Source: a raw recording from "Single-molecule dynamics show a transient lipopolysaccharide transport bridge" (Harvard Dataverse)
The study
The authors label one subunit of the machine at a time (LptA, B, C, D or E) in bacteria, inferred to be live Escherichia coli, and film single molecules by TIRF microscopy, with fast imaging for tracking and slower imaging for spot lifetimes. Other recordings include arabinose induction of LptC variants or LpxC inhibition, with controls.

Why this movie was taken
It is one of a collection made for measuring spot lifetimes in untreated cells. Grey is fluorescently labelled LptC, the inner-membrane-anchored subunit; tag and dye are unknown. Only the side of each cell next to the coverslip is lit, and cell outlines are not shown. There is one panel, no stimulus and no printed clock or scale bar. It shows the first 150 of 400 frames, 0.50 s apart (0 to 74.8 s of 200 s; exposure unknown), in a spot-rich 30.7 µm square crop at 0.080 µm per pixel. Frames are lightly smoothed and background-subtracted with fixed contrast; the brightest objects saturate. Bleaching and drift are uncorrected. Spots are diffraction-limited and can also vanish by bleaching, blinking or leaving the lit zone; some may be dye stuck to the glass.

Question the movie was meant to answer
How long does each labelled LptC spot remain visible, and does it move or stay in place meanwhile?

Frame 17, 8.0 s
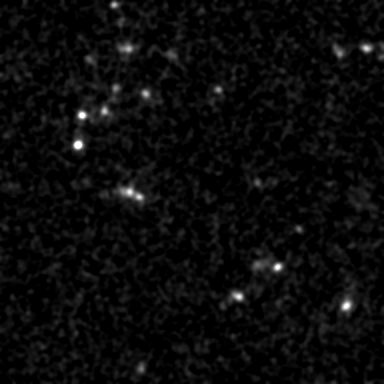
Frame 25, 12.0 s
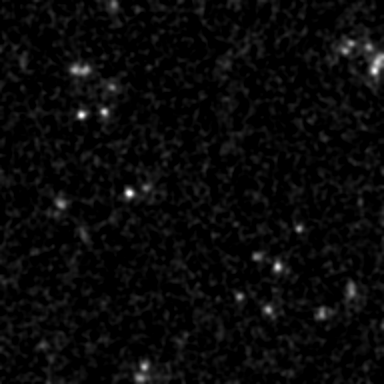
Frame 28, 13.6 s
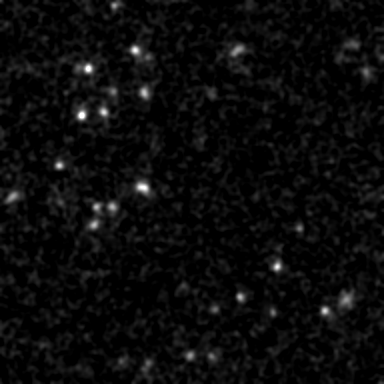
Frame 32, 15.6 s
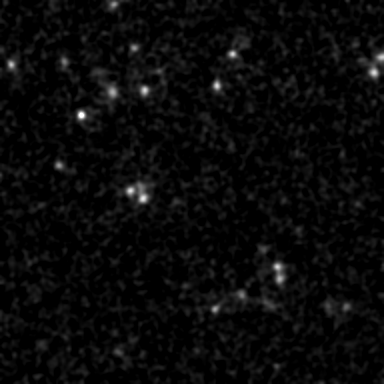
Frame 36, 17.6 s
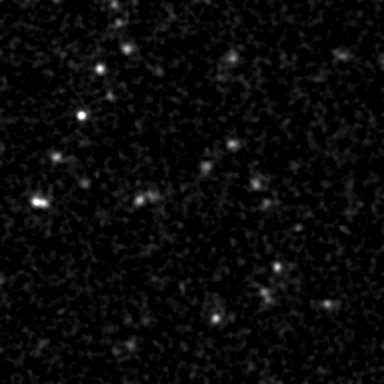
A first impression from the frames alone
The site of a 9 s LptC hold is reoccupied several times over the next 45 s. Seen: the LptC settled from about 7.5 s and lost by 17.1 s marks a place where compact signal is again present at 27.1-27.6 s, at 42.7-44.7 s, at 48.7-51.2 s and at 56.2-59.7 s, by eye within about 0.2-0.3 µm. The notes treat these as separate events. Inference: because the site is usable again after a long hold, that hold probably ended by release or by bleaching followed by exchange, not by permanent blockage with a dark LptC. Reuse after 10-15 s gaps is harder to explain by short blinking, though long dark states remain possible.

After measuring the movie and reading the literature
Bright cell tip mistaken for a reused site
A spot in one bacterium that seemed to be used again and again by LptC proteins is, on measurement, one pause, a molecule passing by, and a second long pause about a fifth to a third of a micrometre away, and in four movies repeat pauses at one place were not clearly more common than chance.

Two tests the claim asked for could not be run: the full 200 s trace, and LptC unable to bind LptA. Motion of this one cell against the glass could not be measured either; the attempt was biased by its own mask.

The claim is that one place held an LptC molecule for about 9 s, lost it, and was taken up again several times. The first hold is real: frames 16-34 at the end of a cell. Of the four later intervals, none is a clean return. At 27 s a spot crosses the site, about 0.57 um in 1.5 s. The 42.7-44.7 and 48.7-51.2 s intervals are one dimmer hold, linked from frame 85 to 120. It lies 0.34 um from the first hold by anchor drift correction, 0.31 um by image registration and 0.21 um uncorrected, with standard errors of about 0.01-0.015 um. At 56-60 s several spots crowd the cell end and one passes over the first site, so that interval cannot be tested.

Signal episodes are ordinary there: 74% of points within about 1 um have at least as many. Against this reading, total signal time is unusual, matched by 1.5% of the patch.

I then asked whether paused LptC returns to old sites in four LptC movies. Among 251 holds surrounded by mobile signal, 15 return pairs lie within 0.12 um, against 14.5 expected from nearby mobile detections. Simulated returns in 5.6% of holds would have been detected; 3% would not reliably have been. Against this, without the filter 364 holds show a modest excess within 0.08 um (22 vs 14.5, p 0.02). Twelve of those 22 pairs are at spots with little surrounding signal, which suggests blinking or stuck dye but does not prove it. The filter was chosen after seeing those pairs, and a looser cut keeps the excess (17 vs 9.9, p 0.025). In the one LptB movie a weak filtered excess remains (8 vs 3.5, p 0.037).

Could the imaging have produced the impression? Yes. TIRF shows a two-dimensional projection of a curved, narrow cell end, the 2x-enlarged smoothed spots are about 0.5 um wide, the field drifts, sampled stills hid the crossing and the continuity of the second hold, and the 75 s excerpt limits longer gaps.

What is seen is positions and timing. Whether the episodes are different molecules, and why each hold ended, is untested, so this neither supports nor refutes release, bleaching or blockage. The nearest paper opened, PMC5147803, reports single envelope proteins confined at the same scale. The source paper could not be opened. Nothing new remains from this observation.

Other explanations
1. True re-use of one fixed site by exchanging LptC at this point (about 4%). Against: 0.21-0.34 um separation; 0 of 4 clean returns. For: high total signal time; the crowded 56-60 s interval cannot be tested.
2. Same dye blinking (about 2% here). Against: different position and dimmer second hold (106 vs 170). Blinking or stuck dye is a likely but unproved source of the unfiltered zero-distance excess: 12 of the 22 LptC pairs within 0.08 um are at spots with little surrounding mobile signal.
3. The cell, not the molecule, moved by 0.2-0.3 um (about 6%). To merge the holds the cell would have to move +2.6 px in x while the glass drifts about -2 px. Masked registration of the host cell gives 0 +- 0.3 px, but the fixed mask biases it to zero (the anchor cluster returned exactly 0), and the cells below give -1.4, -0.8 px with poor correlation, so this test failed to decide.
4. A patch at the cell pole that attracts LptC in general (about 3%). Outside the hold frames this end is no brighter than the rest of the cell.

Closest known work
Nearest paper opened: PMC5147803 (passages): single TonB and FepA molecules in E. coli envelopes are confined to regions about 0.27 and 0.18 um in radius. Same scale as the 0.2-0.3 um tolerance of the first reader; differs in following one molecule in a region, not successive molecules at a site. Nothing is left as new here.
PMC12498426 (opened, passages): cites the source for LPS binding extending bridge lifetime; nothing on re-use in the passages read.
PMC13742822 (opened, abstract-length text, no match).
PMC10842706 (source; could not be opened).
PMC5691105 and PMC5078992 (not opened; openings only): temporary immobilisation in animal membranes; cell-wall synthases in E. coli.

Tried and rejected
A first excess of tight repeat pairs (12 vs 6.5 within 0.08 um at gaps of 1-15 s) looked like re-use. Half of the pairs at those gaps and 12 of 22 overall are at spots with little surrounding mobile signal, as blinking dye on glass would give. Requiring at least 20 mobile detections around each hold brings it to 10 vs 8.3 +- 3.0 (p 0.35); a looser cut of 10 leaves 17 vs 9.9 (p 0.025), and a stricter one of 30 gives 9 vs 5.9 (p 0.135). The filter was chosen after seeing the pairs.
Correction to my first report: its '20% of holds' simulation actually moved 11% of holds, so the power is now given by moved fraction.
Wrong initial anchor coordinates, corrected in a check. Local cell registration failed to decide.

